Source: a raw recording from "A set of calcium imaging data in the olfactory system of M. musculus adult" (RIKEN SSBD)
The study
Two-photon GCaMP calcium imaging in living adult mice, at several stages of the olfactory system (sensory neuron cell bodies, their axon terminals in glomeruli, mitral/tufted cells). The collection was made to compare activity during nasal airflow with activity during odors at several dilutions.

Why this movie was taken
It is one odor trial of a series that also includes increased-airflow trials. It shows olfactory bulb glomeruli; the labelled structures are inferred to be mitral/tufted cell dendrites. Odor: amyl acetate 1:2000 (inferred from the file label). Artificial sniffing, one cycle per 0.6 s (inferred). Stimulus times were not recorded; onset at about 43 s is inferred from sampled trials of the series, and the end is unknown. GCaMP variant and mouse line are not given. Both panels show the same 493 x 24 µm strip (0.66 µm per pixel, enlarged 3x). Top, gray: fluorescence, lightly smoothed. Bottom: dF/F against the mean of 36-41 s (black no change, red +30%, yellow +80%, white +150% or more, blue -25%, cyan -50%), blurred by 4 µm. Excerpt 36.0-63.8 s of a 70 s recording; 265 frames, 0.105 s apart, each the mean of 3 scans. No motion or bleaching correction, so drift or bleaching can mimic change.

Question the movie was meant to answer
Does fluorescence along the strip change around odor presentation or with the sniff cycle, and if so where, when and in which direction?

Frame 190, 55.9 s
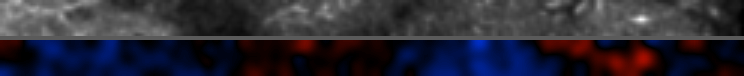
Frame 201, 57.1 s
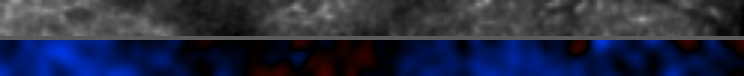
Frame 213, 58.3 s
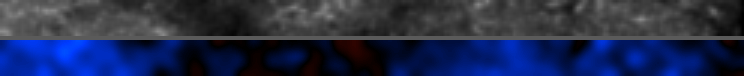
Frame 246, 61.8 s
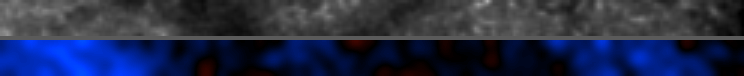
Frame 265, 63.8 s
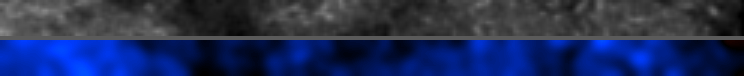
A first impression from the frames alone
After the stimulus, resting calcium and sniff coupling fall together at both ends. Notes: levels settle about 17% (left) and 11% (right) below baseline, while the sniff swing shrinks from about 12 to 4% and from 8 to 2-3%. The stretch right of the middle keeps about 6% of its 8%. The sampled frames show the ends low until 63.8 s with no recovery. Uniform bleaching scales level and rhythm equally, so it cannot remove two thirds of the rhythm with 11-17% of the brightness. Inference: the tufts may lose airflow-driven input for at least 6 s through receptor adaptation, presynaptic inhibition or lasting postsynaptic inhibition. A change of airflow at valve closing would also do this.

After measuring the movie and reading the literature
After stimulation, driven glomeruli lose their sniff rhythm
In one odor trial and one stronger-airflow trial on the same strip of a mouse's olfactory bulb, the places that had responded most became dimmer afterwards and followed each sniff more weakly for about eight seconds, and which places lost most differed between the two stimuli.

What could not be tested comes first: there is no blank trial, no nasal-flow record, no repeat of either stimulus, and no view of the sensory terminals. The cause is therefore open.

What is seen is firm. Tufts in the bulb follow each sniff even in plain air, probably because receptor neurons sense airflow. After amyl acetate, the left end of the strip keeps 33% of this rhythm and the right end 39%, while the right-middle region keeps 80% and the middle shows no clear loss. So 2 of 4 regions lose about two thirds. Level falls in 4 of 4: by 17% and 11% at the ends, as reported, and by 5-8% between. Sniff pacing stays at 1.66 Hz.

The one other movie, stronger airflow without odor, shows the same kind of loss in 3 of 4 regions, but the worst is now right-middle, which keeps 42%. That region had responded most to airflow. In 4 of 4 regions more rhythm was lost in the trial with the larger response, though only 3 of 4 have separated intervals and the left end's early responses hardly differ. Across column bins the paired relation with the early response holds (rho -0.82, circular-shift p 0.032) and survives dropping any region.

Against this reading: the response late in the stimulus predicts poorly (rho -0.43, p 0.29); the whole-stimulus mean gives p 0.065 over bins and single trials give 0.065-0.081; within the middle and right regions the bins do not follow the rule; and the middle dims after odor with hardly any sustained response.

A simple fall in airflow should not spare the most airflow-sensitive region after odor, but may contribute. Bleaching scales rhythm and level alike. Display gamma, detrending, clipping and saturation do not produce the ratios; a small focal shift is not excluded. A nonlinear indicator could merge the two changes into one. At the left end the rhythm was already low during odor at near-baseline level (6.4 against 10.3%), which argues against this, although odor- and airflow-driven swings might cancel there.

'No recovery' needs softening: the left end and right-middle slowly rise in the odor trial, and the three regions measured in the air trial all rise.

I hold at about 60% that, on this strip, strongly driven regions were left less responsive to plain airflow for about eight seconds. The nearest opened paper, PMC4585128, shows minutes-long loss of odor responses after a long odor; new here are the resting rhythm as the affected signal and airflow as a sufficient stimulus. The probable source paper could not be read.

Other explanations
1. Drop in nasal flow at valve closing. As the only cause about 12%; as a contributor plausible, especially in the air trial. For: all four regions fall in level in both trials, including mid after odor. Against: Rmid, the strongest responder to airflow, keeps about 80% after odor while L and R keep 33-39%. This fails if glomeruli differ in the shape of their flow dependence, which is untested.

2. One fall in resting calcium seen through a nonlinear indicator, so level and rhythm are one change. About 30% as part of the account; it would not change which regions are depressed. For: the two fall together (bin rho 0.70 odor, 0.46 air). Against: matched-level test, L in the odor trial, 6.4% against 10.3% with level within 8% of baseline. It is the clearest case: L, Rmid and mid in the air trial and Rmid in the odor trial show no such loss at matched level; R is slightly low in both; mid in the odor trial is low (1.6 against 3.5%). Rhythm during odor can also fall because odor- and airflow-driven swings cancel, which is not separated here.

3. Bleaching. About 3% as main cause; may add to the level drop. Against: rhythm falls far more than brightness; slopes before the stimulus are only -0.2 to -0.8%/s; partial recovery; the pattern swaps. The odor trial is about 14% dimmer overall than the air trial yet starts with the same percent rhythm in L.

4. Focal shift or motion. About 7%. Against: shift at most 0.1 µm, texture r 0.91-0.97. R in the odor trial has the lowest texture match (0.91), so a local z-shift is not formally excluded.

5. Residual odor masking airflow input. About 10%. Against: level is below baseline, and the odor-free trial does the same.

6. Glomeruli with strong resting rhythm simply lose more. About 10%. For: rho -0.54 in the odor trial. Against: not significant in air (-0.26, p 0.21), and it cannot produce the swap.

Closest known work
Nearest: PMC4585128 (passages opened). Mouse glomerular GCaMP2; a 30 s odor reduces later responses to that odor to 70% at 1 min, recovered by 6 min; the title attributes this to reduced peripheral input. Same: loss after prolonged stimulation. Left as new: the test signal is the resting sniff rhythm and level in plain air, airflow alone also does it, and the affected regions differ by stimulus.

PMC8474650 (passages opened): mitral/tufted output adapts more than receptor input (0.71 against 0.88 at the third pulse); most two-photon output responses return to baseline after odor, unlike here. Differs: test is repeated odor pulses.

PMC5719977 (passages opened): mitral cells adapt to continuous odor, more when the initial response is larger. Same rule; differs: adaptation during odor.

PMC3027679 (passages opened): rat; odor-free nasal flow drives the bulb's slow rhythm. No aftereffect in the passages read.

PMC7378796 (passages opened): baseline sniff-locking in receptor terminals and mitral/tufted GCaMP; no aftereffect in passages read.

PMC8369031 (review), PMC3432043 and PMC4672005 (passages opened): adaptation and respiratory coupling; no match in the passages read.

Patterson et al. 2013, odor afterimage: citation only, not opened.

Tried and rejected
Phase shift of the rhythm: fitted phases depend strongly on the fitted frequency at t of about 60 s, so not used. Naive bin-wise Spearman p-values (1e-8 to 1e-11) rejected because neighbouring bins are correlated; circular-shift nulls used. Overlapping-window CIs replaced by non-overlapping ones. Late-stimulus response as predictor: failed. 'Both ends only' rejected: level falls in 4 of 4 regions, and after airflow the worst region is not an end. 'No recovery' partly rejected. Bleaching, motion, clipping, saturation and duplicate frames rejected as main cause. A check was a script error with no result.

DISPLAY AND EXCERPTING: undoing or keeping the gamma changes the fraction kept by 0.03 at most, and quadratic in place of cubic detrending by 0.02 at most. Smoothing and averaging of three scans act alike before and after (inference). Choosing early or late halves of the windows moves it by up to about 0.1 in L, R and Rmid and more in mid, consistent with recovery, and keeps the order of L, R and Rmid. The excerpt ends at 63.8 s of 70 s, so later recovery is unseen. Ten literature searches found no report of the resting sniff rhythm falling after stimulus end in the most driven glomeruli.

